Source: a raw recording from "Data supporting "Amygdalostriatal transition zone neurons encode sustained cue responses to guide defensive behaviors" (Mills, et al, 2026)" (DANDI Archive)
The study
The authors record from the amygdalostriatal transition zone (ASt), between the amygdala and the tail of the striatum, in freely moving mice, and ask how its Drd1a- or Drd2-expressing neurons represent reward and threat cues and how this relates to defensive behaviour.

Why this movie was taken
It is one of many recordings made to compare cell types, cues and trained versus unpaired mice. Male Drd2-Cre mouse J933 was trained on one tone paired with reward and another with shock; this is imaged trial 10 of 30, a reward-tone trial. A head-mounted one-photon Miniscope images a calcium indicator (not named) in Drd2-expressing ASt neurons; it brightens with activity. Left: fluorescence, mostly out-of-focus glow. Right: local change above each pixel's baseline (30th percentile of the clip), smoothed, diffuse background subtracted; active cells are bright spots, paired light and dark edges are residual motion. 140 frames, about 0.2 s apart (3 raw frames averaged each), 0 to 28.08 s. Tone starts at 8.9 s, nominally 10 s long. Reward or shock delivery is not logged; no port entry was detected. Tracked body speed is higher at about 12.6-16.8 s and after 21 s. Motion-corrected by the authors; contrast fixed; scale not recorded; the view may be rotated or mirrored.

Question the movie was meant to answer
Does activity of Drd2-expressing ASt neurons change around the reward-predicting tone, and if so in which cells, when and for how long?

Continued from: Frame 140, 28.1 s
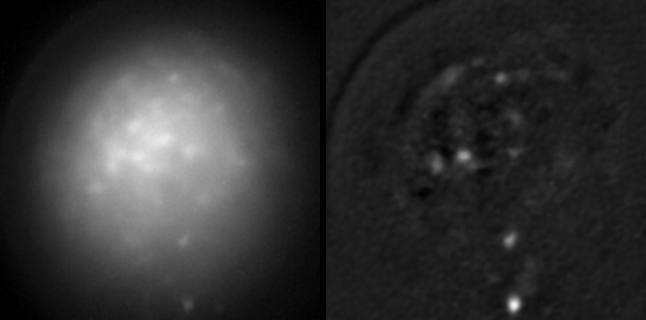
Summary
Drd2-expressing ASt neurons are probably inhibitory projection cells that stay quiet until enough excitatory input converges; spiking then admits calcium, which takes a second or more to clear. Here a small, changing set was active throughout. The patchwork at 0 s was largely displacement. From about 0.4 s, cells started up in turn, before any tone, and by 8.5 s the lower left and upper right cells dominated. The tone (8.9 s) brought no broad response. Two outlying sources began within about 0.2 s of it, the lower left cell began to decline at about 9 s, and a lower-centre cell rose from about 9.6 to 11.1 s, then faded. Starts became more frequent at 13–18 s, from the faster movement onward, and most frequent at about 19–23 s, around tone offset and renewed movement; several were repeat bouts of cells active before the tone. By 28.1 s the main cluster had quietened while two cells below it remained bright.

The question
Partly. The movie shows when individual cells were active, but not that the tone caused it. No population-wide change followed tone onset. Candidates are the isolated lower source and the elongated upper right source (both from about 9.1 s, peaking by 9.5 and 9.9 s) and the lower-centre cell (rising about 9.6–11.1 s, then fading over several seconds). Against them, cells started at nearly two per second before the tone, about one in five 0.4 s windows then held two or more starts, and the lower source fired similar short bursts at about 20.4 and 23 s. One unpaired-mouse trial also showed two starts within 0.6 s of its tone. The lower left cell's decline from about 9 s cannot be called suppression, because it followed a spontaneous bout. Consistent timing across trials is needed, with reward times and the shock tone for comparison.

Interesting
1. The same cells fired repeatedly: the central (about 3 and 19 s), right (4–6 and 19–21 s), left (1.5–2.8 and 13–14.5 s) and lower-edge cells (0.5, 13–14 and 24–25.5 s), so much of the activity around tone offset reused cells active without a tone. Moderate to high confidence, from matching positions after allowing for tissue shift. The lower-edge cell was twice followed 2–3 s later by the farthest cell, but not after its first bout, so a fixed sequence is unlikely. Test: track cells across trials against time-shuffled data.

2. Calcium rose for about 0.6 s in some cells (lower right, brief lower source) and about 3 s in others (lower left, top), and halved in about 1 s or in 3–9 s. The slow fades are therefore probably not clearance alone but include tapering firing, perhaps from longer depolarised states; cells may also differ in indicator level or buffering. Moderate confidence in the difference, low in its cause. Test: deconvolve traces; record membrane potential.

3. The left pair started almost together (22.0–22.4 s) but rose for different lengths of time, suggesting shared local input with different responses. Low confidence: one event, and scatter can mimic it. Test: two-photon imaging of correlation against distance.

